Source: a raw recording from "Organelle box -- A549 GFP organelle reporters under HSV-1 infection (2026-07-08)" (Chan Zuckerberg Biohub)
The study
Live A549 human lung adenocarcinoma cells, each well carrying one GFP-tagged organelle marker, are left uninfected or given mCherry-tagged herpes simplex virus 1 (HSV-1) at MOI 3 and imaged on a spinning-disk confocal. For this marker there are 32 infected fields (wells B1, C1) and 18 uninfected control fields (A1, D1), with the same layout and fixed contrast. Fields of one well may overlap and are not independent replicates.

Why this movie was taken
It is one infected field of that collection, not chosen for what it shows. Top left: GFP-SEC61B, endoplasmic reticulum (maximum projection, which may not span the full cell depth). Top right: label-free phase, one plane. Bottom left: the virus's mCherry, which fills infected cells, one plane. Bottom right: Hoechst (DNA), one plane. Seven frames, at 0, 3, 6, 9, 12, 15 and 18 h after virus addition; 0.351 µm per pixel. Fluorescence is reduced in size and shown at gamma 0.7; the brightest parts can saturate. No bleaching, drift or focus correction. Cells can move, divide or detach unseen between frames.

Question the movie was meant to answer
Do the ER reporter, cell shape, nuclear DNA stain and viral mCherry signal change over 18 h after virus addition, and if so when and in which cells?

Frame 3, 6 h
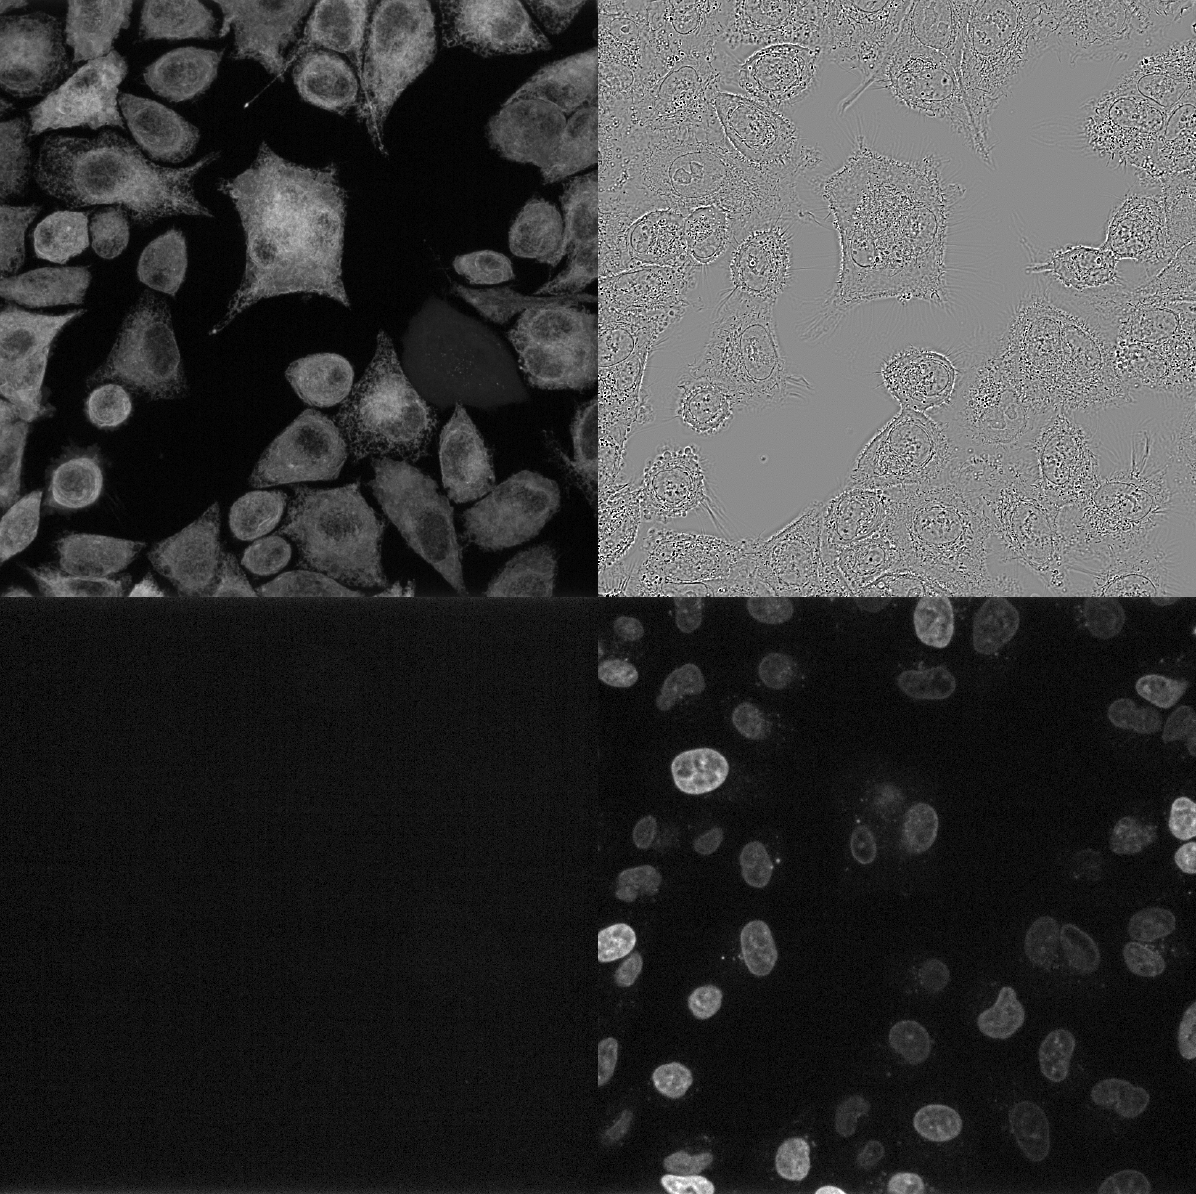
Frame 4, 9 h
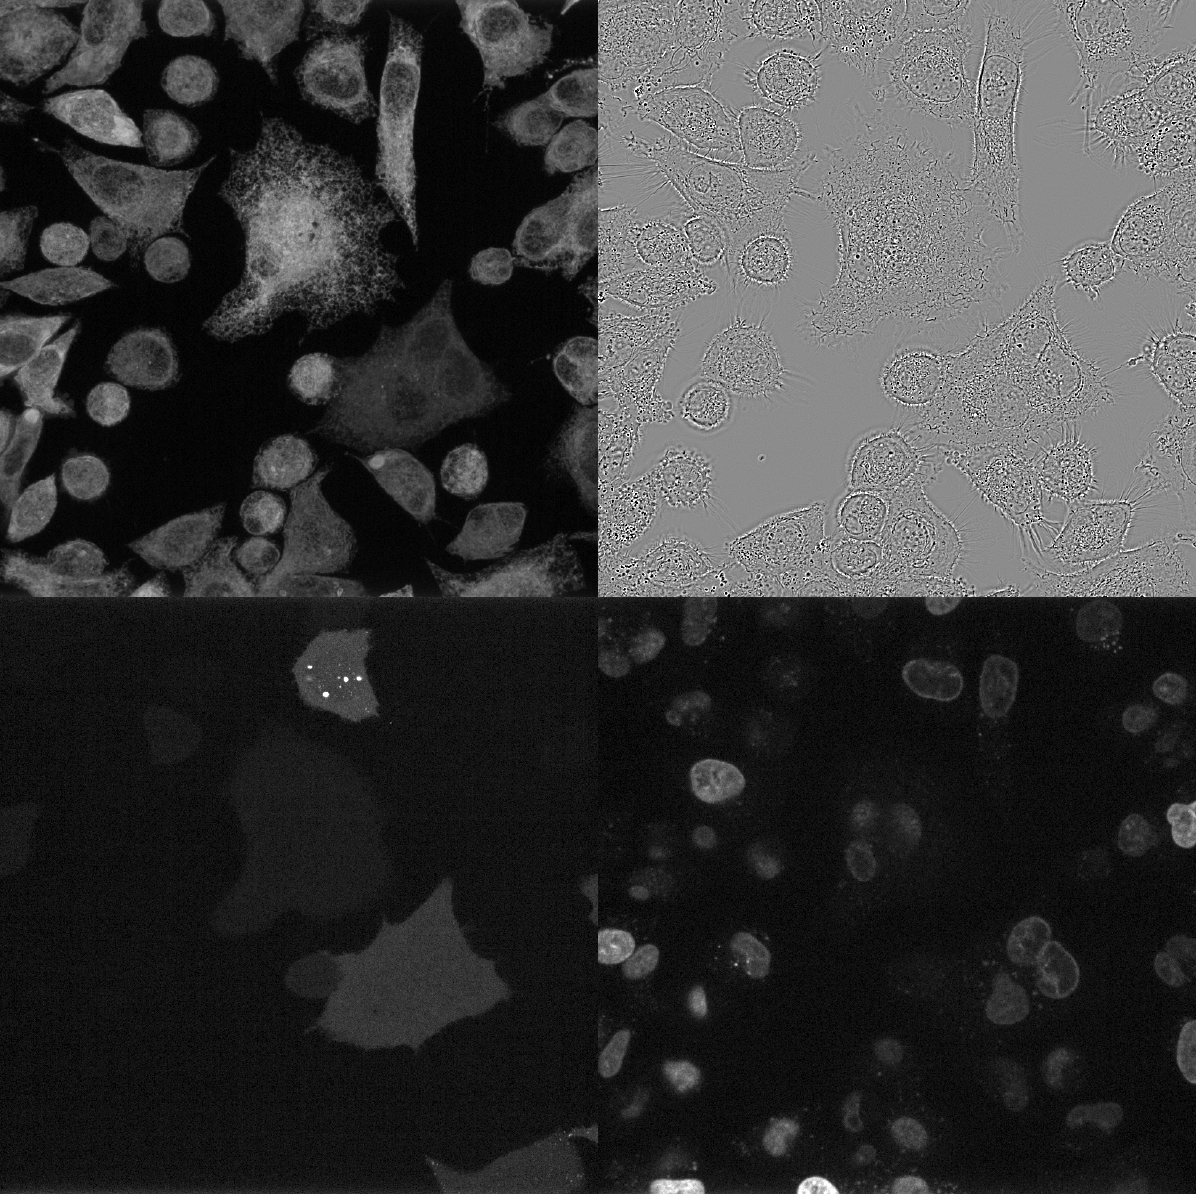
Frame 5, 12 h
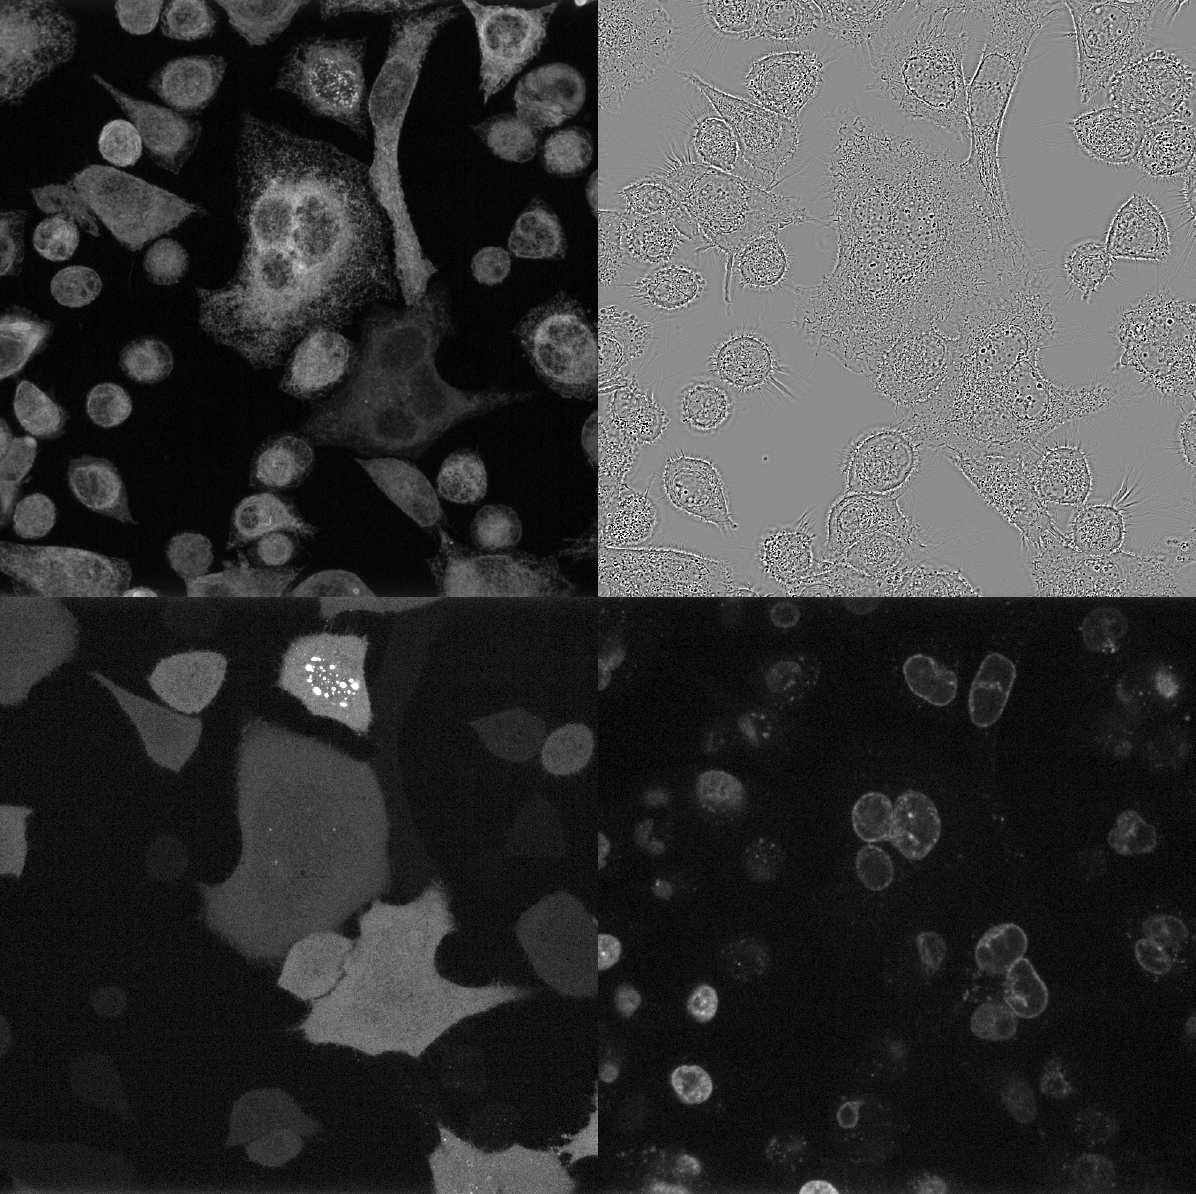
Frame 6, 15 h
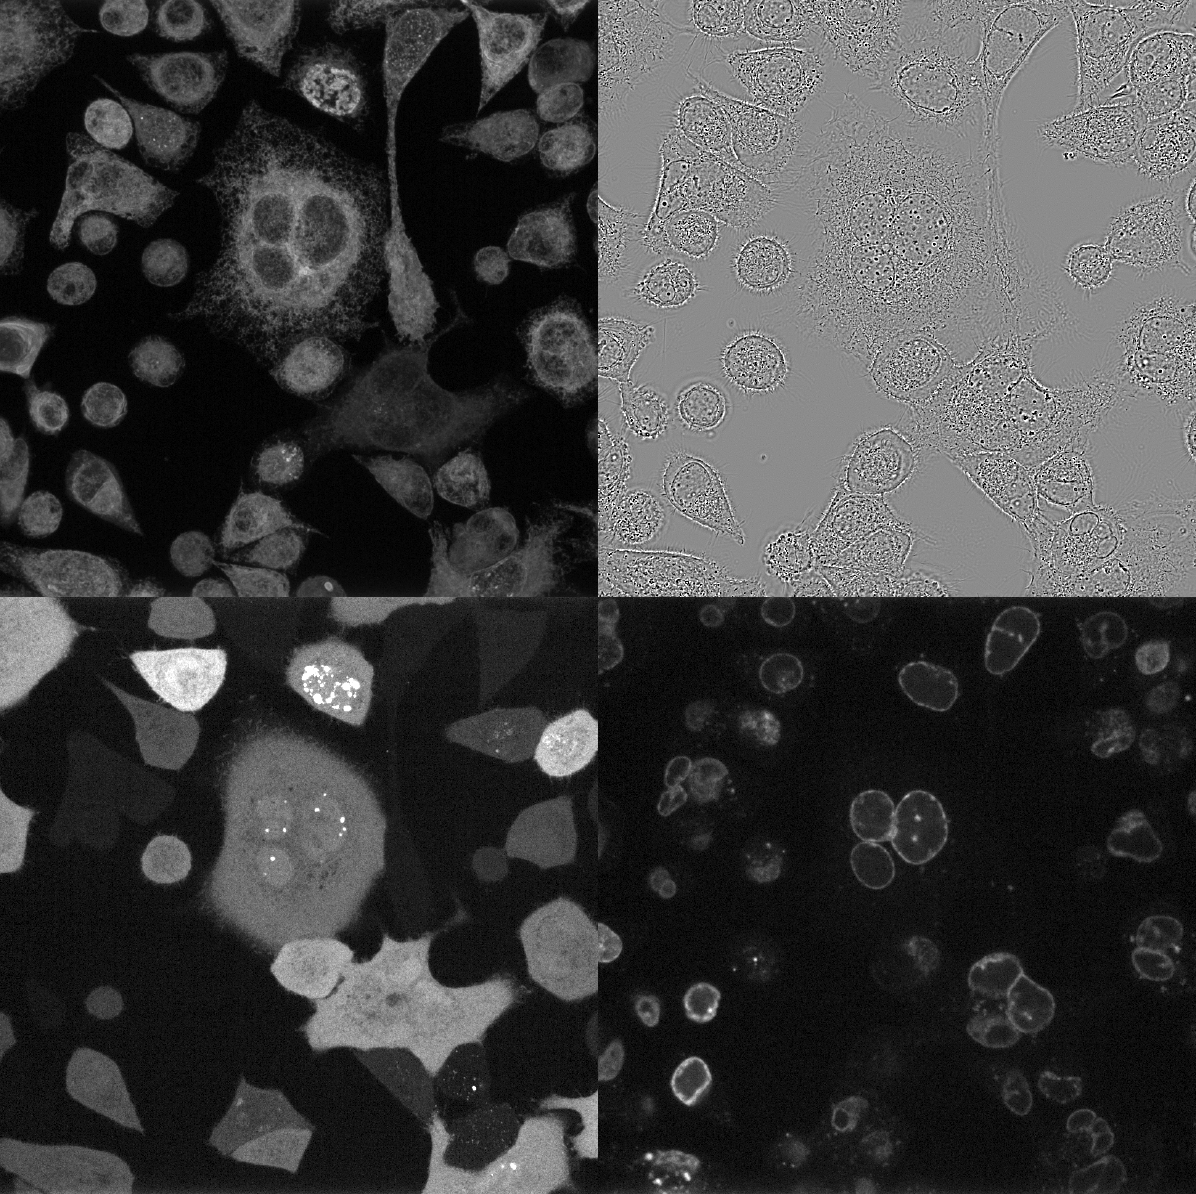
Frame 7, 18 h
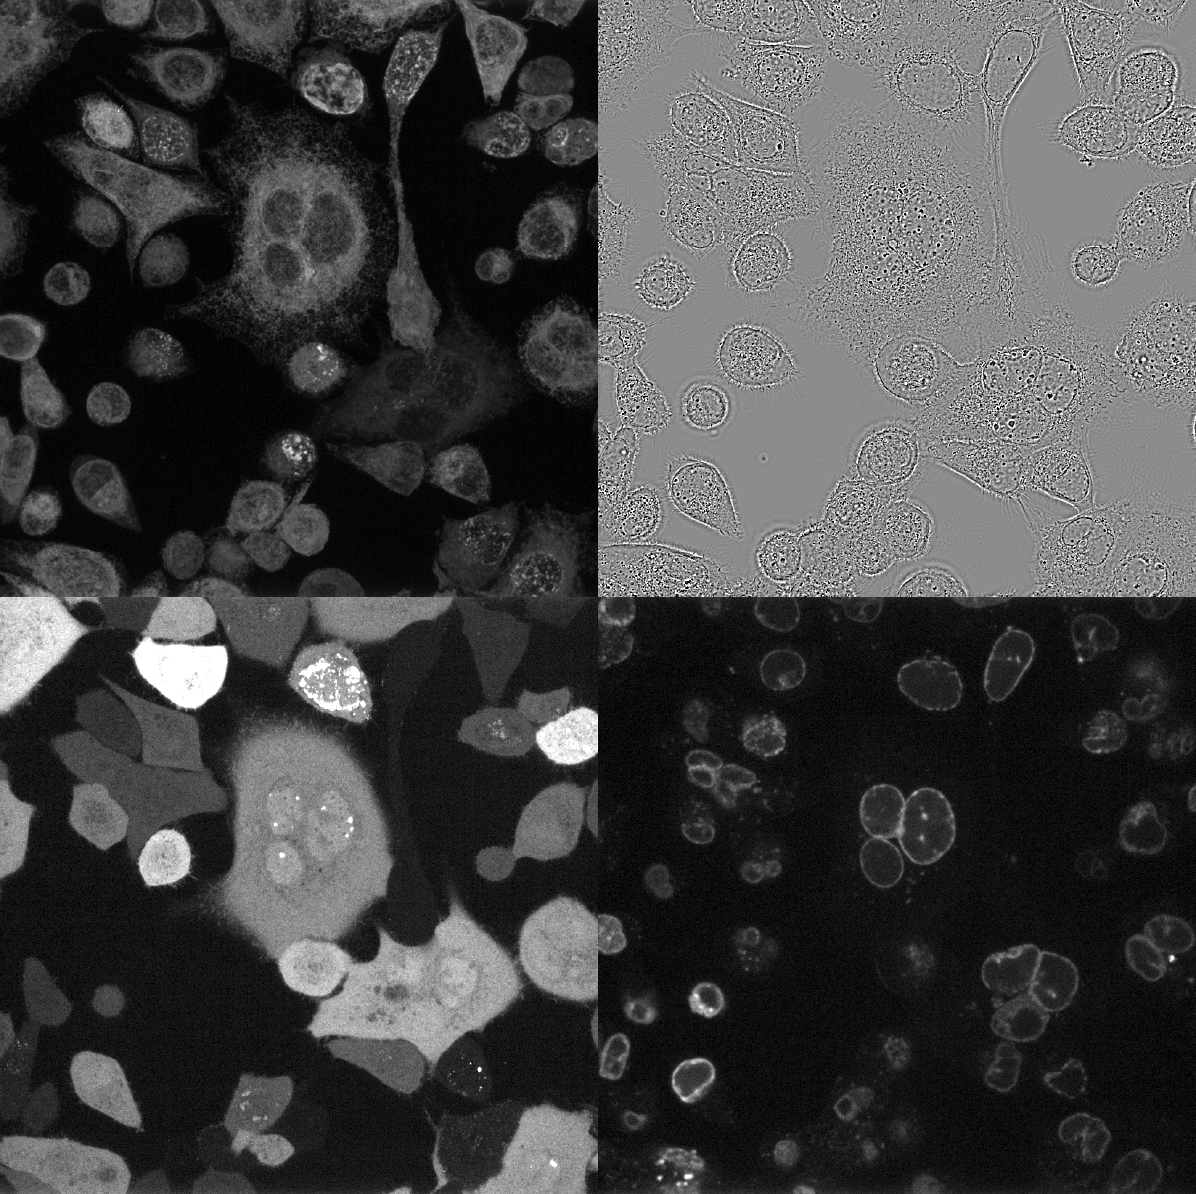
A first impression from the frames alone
Chromatin rims and SEC61B clumps in cells with almost no viral mCherry. Seen: the elongated cell has a clear Hoechst rim from 12 h and SEC61B puncta by 15-18 h, while its mCherry stays barely above background. A small round cell at the lower left also has a strong rim with faint mCherry. Controls reportedly lack both changes. Inference: infection may progress with weak or delayed reporter expression, some viruses may have lost or silenced mCherry, or these cells may respond to infected neighbours. mCherry alone would then undercount affected cells.

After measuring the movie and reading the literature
Infected-looking nuclei in cells with faint viral reporter
In four herpes-infected fields, 6 of 25 measured nuclei whose DNA had moved to the edge by 18 h lay in cells with only faint viral red signal, but no strongly changed nucleus was found in a cell with none, so the reporter's brightness is a poor guide to nuclear change and infection itself was not tested.

What cannot be tested comes first: nothing here shows viral antigen or viral DNA, and mCherry was taken in one plane, so "infected" is an inference for every faint cell.

HSV-1 replication compartments push host chromatin to the nuclear edge, as filmed before with Hoechst (PMC6832731). Do cells here reach that state with almost no mCherry? Across four infected fields at 18 h, 25 of 71 segmented nuclei have a rim score above 1.3. Six of the 25 have net mCherry below 40, and only two, both weak rims, are below 10. Controls give 0 of 347.

The elongated cell is the best case, and the only one of six rimmed nuclei in its field at 18 h. Its nucleus is smooth at 9 h and sharply rimmed at 12 h, reaching 2.38 against a control maximum of 1.22. Its mCherry appears in the same interval and stays 12-23 units above local background while two tracked neighbours rise three- and twelve-fold. Nucleus and cell outline are sharp, and glare is too small to explain the signal. Its ER puncta are visible, but their granularity exceeds every control in one measure and falls inside the control range in a more tolerant one.

Other examples shrink on checking. The lower-left round cell is a late starter, faint only at 12 h. Two rounded cells are at mCherry background at 18 h. Cell B's SEC61B clumps exceed all controls; cell A's do not reliably. Neither has a clean rim, and a signal at another height is not excluded.

Faint-reporter rims recur in field_B_1_12 (4 of 11), not in field_B_1_15 (0 of 4), and once weakly in field_C_1_14 (1 of 4). One B1 cell rimmed at 15 h was already faintly positive and brightened by 18 h.

Against a simple "faint but positive" rule, six weak rim scores (1.30-1.51) occur at net mCherry below 10, two of them at 6 h before any reporter is seen. They may be early rims, rounding or noise.

The likeliest reading is late or low-output infection, with nuclear change only loosely tied to reporter brightness. Reporter loss or silencing could explain the plateau; a bystander response could explain cells A and B.

In kind this is known: a dual-reporter HSV-1 left 25% of cells with one reporter and not the late one (PMC12153267). I found no print account of a strong rim with a flat reporter, or of SEC61B clumps. Projection could exaggerate clumps over nuclei; it cannot create the single-plane rim.

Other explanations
1. Reporter-silenced or reporter-lost virus, alone or mixed. For: low plateau of the elongated cell; cell B's clumps at background mCherry. Against: no rim above 1.51 at net mCherry below 10. About 10%; needs antigen or genome staining.
2. Bystander or stress response. For: reporter-negative cells in infected wells round up, and the weak rims at background mCherry could be this. Against: the strong rims are all mCherry-positive. Under 5% for strong rims; perhaps 30% for cells A and B.
3. Plane or projection artefact. GFP is a maximum projection, so clumps above or below the nucleus are flattened onto it; Hoechst and mCherry are single planes. Elongated cell: nucleus and mCherry outline are both sharp, so unlikely. Cells A and B: Hoechst is blurred or mottled, so a missed signal at another height is not excluded, although another round cell with blurred Hoechst has bright sharp mCherry.
4. Neighbour glare or channel leak. Local background reaches about 33, and the signal exceeds it by 22.5±0.9. Control cells and gaps agree within about 1 unit. Rejected for the elongated cell; the two weakest B1 cells (net 9-13) are less secure.
5. Uninfected rounded cells with rims. 0 of 347 control nuclei, but controls hold few rounded cells, so this is a weak test for rounded cells.

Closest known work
Nearest, opened: PMC12153267 (passages): dual-reporter HSV-1, HeLa, MOI 5, 24 h; 67% positive for both reporters, 25% TagRFP-ICP47-positive but Venus-Us11-negative. Same: one reporter misses infected cells. Differs: no chromatin or ER readout in passages read.
PMC6832731 (opened, passages): live Hoechst with EYFP-ICP4; marginalization coincides with replication-compartment enlargement. Same: the rim. Differs: cells for tomography were selected by reporter.
PMC6570482 (opened, passages): ICP4-YFP and scRNA-seq; viral transcripts 0-36% per cell, ICP4-negative cells interpreted as abortively infected. Differs: no rim or SEC61B, fibroblasts.
PMC10374626 (opened, passages): multiplexed fixed-cell imaging; low expression from abortive, intermediate from secondary infection.
PMC5676043 (opened, passages): CFP reporter virus in lung cancer cells, 35±13% CFP-positive.
PMC7948757 (opened, passages): timestamp reporter, variable stages at one time.
PMC5671993 (abstract only): onset varies by more than 3 h. PMC6406291 (abstract only): VAPB with pUL34 at the nuclear membrane.
Left as new: only the pairing of a strong live-cell rim with a low, nearly flat reporter, and SEC61B clumps in one reporter-negative cell.

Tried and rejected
Two SEC61B spot-cluster detectors fired as often on normal ER (0 h; the second also in controls at 18 h); discarded. Fixed-disc granularity made the elongated cell exceed all controls, but the position-tolerant version did not, so that claim is narrowed. My first draft gave 22.9 for a rimmed B1 cell at 15 h: the disc was off the moving cell; re-measured on it, it reads 33-34, so it is not reporter-negative. Net mCherry depends on background choice: the same nuclei shift by several units between checks. Touching nuclei (the trinucleate cell) are missed by segmentation. Cells were followed by eye over 3 h gaps. No antigen, viral DNA or z-stack test could be run.

